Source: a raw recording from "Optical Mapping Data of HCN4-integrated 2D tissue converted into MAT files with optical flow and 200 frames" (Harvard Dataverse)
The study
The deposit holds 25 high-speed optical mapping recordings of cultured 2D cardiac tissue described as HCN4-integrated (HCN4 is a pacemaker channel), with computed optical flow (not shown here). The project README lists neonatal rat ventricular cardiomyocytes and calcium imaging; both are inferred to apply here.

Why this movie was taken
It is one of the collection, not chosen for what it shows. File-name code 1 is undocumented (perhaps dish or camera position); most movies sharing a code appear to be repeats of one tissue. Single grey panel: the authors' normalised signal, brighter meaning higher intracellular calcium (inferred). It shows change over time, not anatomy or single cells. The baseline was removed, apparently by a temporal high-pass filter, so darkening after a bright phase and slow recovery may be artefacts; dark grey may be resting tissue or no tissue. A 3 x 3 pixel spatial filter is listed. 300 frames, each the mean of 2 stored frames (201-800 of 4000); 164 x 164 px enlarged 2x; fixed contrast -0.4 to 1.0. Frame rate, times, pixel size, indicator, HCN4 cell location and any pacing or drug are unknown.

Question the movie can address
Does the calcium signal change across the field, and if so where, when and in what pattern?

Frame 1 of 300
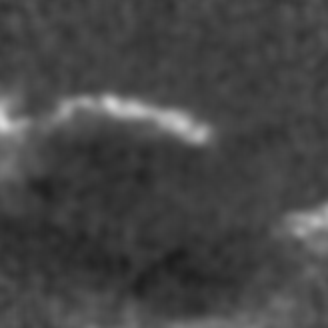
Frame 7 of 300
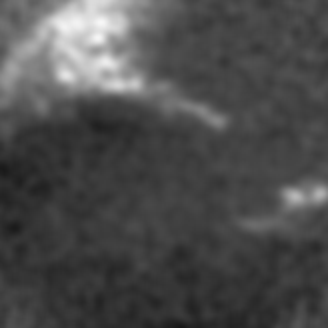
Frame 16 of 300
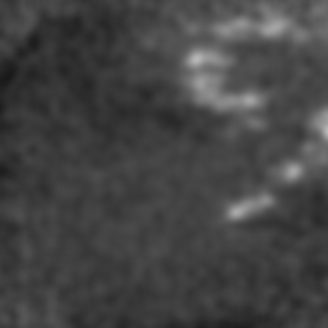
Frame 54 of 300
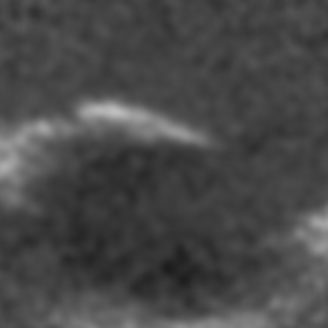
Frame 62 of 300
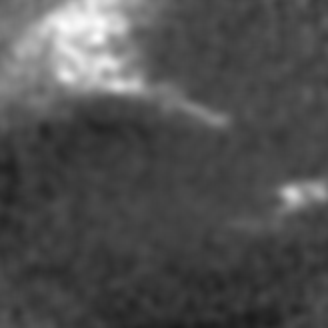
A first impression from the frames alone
Two-loop re-entry around short lines, paced by slow conduction and locked for about five and a half cycles. Frames: the same sequence returns every 54-55 frames without a quiet gap. A forked remnant opens into an arc (35, 86, 146, 197, 257). The upper arm seeds a fast border wave (7, 62, 116, 171, 226, 280) and the lower arm seeds a small front that becomes the next remnant. The free ends never curl or drift. Knowledge: figure-of-eight re-entry shares a central path between two oppositely turning loops; free spiral tips usually curl or wander. Inference: fixed lines of poor conduction anchor both loops and the slow paths set the cycle length. My earlier summary records single rotating waves in other recordings with the same file-name code, so one tissue may support more than one stable re-entrant state; those recordings are not shown here.

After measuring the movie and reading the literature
Figure-of-eight heart wave where one loop wins
In one recording of cultured heart tissue a calcium wave circles two fixed places in opposite directions, but in all five full cycles measured only the lower circle is completed by its own wave, while the upper one is cut short by a collision.

The first reader saw a wave that returns every 54-55 frames along two loops with a shared central path. The pixels bear this out in one recording: the period is 54.7 frames and some tissue is active in every frame. A phase map shows two singularities of opposite sign and no net winding around the field. The pair is present in five of five single cycles, each member staying within 12 px on a line of weak signal. This is figure-of-eight re-entry by topology.

The new point is that the loops are unequal. Around the lower line activation runs forward through the cycle, with a backward run of 0.4-2.2 frames. Around the upper line it also winds once but runs backward for 7.6-8.0 frames, in five of five cycles. With rings jittered 200 times and four ways of timing, the upper reversal exceeded 3 frames in 198-200 of 200. Against this, 26-70 of 200 lower rings also exceeded 3 frames; in the earlier run such reversals lay near the irregular front in the corridor. Kymographs explain the upper reversal: the lower wave climbs the right edge past the corridor mouth and the end of the upper line, and meets the descending upper wave at rows 28-52, in six of six passes. The margin is small, 1.4-3.0 frames after the level of the line.

What is not tested is cause. That the lower loop drives the rhythm, and that the slow corridor and turn (about 3-4 px/frame against 13 on the border) set its period, are inferences. No cut, pacing or anatomy is available. No focal source appears in view, by a search that did find the meeting site, but one outside the field is possible.

Processing is unlikely to create this. Averaging two stored frames blurs about one frame, far less than an 8-frame reversal; the 3 x 3 filter is much smaller than the loops; and high-pass filtering alters recovery more than the order of upstrokes, which gave the same result as peaks. The field is cropped at the edge and the excerpt is 600 of 4,000 stored frames, so longer stability is unknown.

The other three movies each show one rotating wave and share texture with each other but not with this movie, so the idea of several stable states in one tissue is unsupported.

The kind is known: index-theorem work describes paired complete and near-complete loops, and simulations show them round two obstacles. That work holds that near-complete loops also matter for maintenance, so 'bystander' would go too far. What remains is an example in cultured tissue.

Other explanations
(a) Two equal complete loops joining at the corridor mouth: the meeting zone lies beyond the upper line in 6 of 6 passes, with an upper reversal in 5 of 5 cycles; but the margin is small. 0.12. (b) Hidden focus or pacing: none found in view, continuous activity; a source outside the cropped field or a weak one below 9 px cannot be excluded. 0.05. (c) False singularities from conduction block or from the Fourier fit: peak and upstroke times on rings wound in 200 of 200. 0.02. (d) One tissue switching between single and double re-entry: amplitude texture of the other three correlates 0.44-0.61 with each other and -0.05 to 0.01 with this movie; with shifts 0.53-0.69 against at most 0.28. But texture depends partly on the wave path, noise maps had a weak control, and a rotated patch search was not discriminating, its null reaching 0.73. 0.15, really undecided between a different tissue and a different field. (e) Functional block lines instead of structure: not excluded, 0.4.

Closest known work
Nearest: PMC12575307 (passages opened). Index theorem in scar-related ventricular tachycardia: loops come in opposite pairs, at least one complete, the other complete or near-complete; near-complete loops have a large forward and a short backward part. Same signature. Differs: simulated and clinical tachycardia, not cultured sheets; it also argues that near-complete loops contribute equally to maintenance and should not be called passive, which my data cannot test. PMC13705599 (passages opened): simulated complete and near-complete rotation round two obstacles, plus rat-heart and clinical maps. Differs: no cultured sheet in passages read. PMC4533242 (passages opened): dog infarct double-loop with shared isthmus; there the fronts coalesce and enter together. PMC4452796 (passages opened): single spontaneous re-entry with a slow segment in neonatal rat monolayers. PMC6004038 (passages opened): stable re-entry round lines of block in HL1-6 monolayers. PMC9713696 (passages opened): fibroblast co-culture; the passages returned covered expression data only. Nishimura 2021, pseudo-figure-of-eight: seen only as a reference title in a check. PMC12672457: abstract only. Left as new: an example in cultured tissue.

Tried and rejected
Noise-map tissue matching: weak positive control of 0.11-0.19. Patch search with rotations: null reached 0.73. Local earliest/latest search at radius 6 missed even the known meeting site, so only radius 9 counts. Two-cycle alternans: autocorrelation no higher at lag 109 than 55. The near 2:1 ratio of periods (54.7 and 27.3) was not pursued, frame rates being unknown. One search was refused at the limit. My first report said no site fires ahead without having tested it, and put the meeting zone about 40 px past the mouth at rows 36-46; the wider range is 28-52.

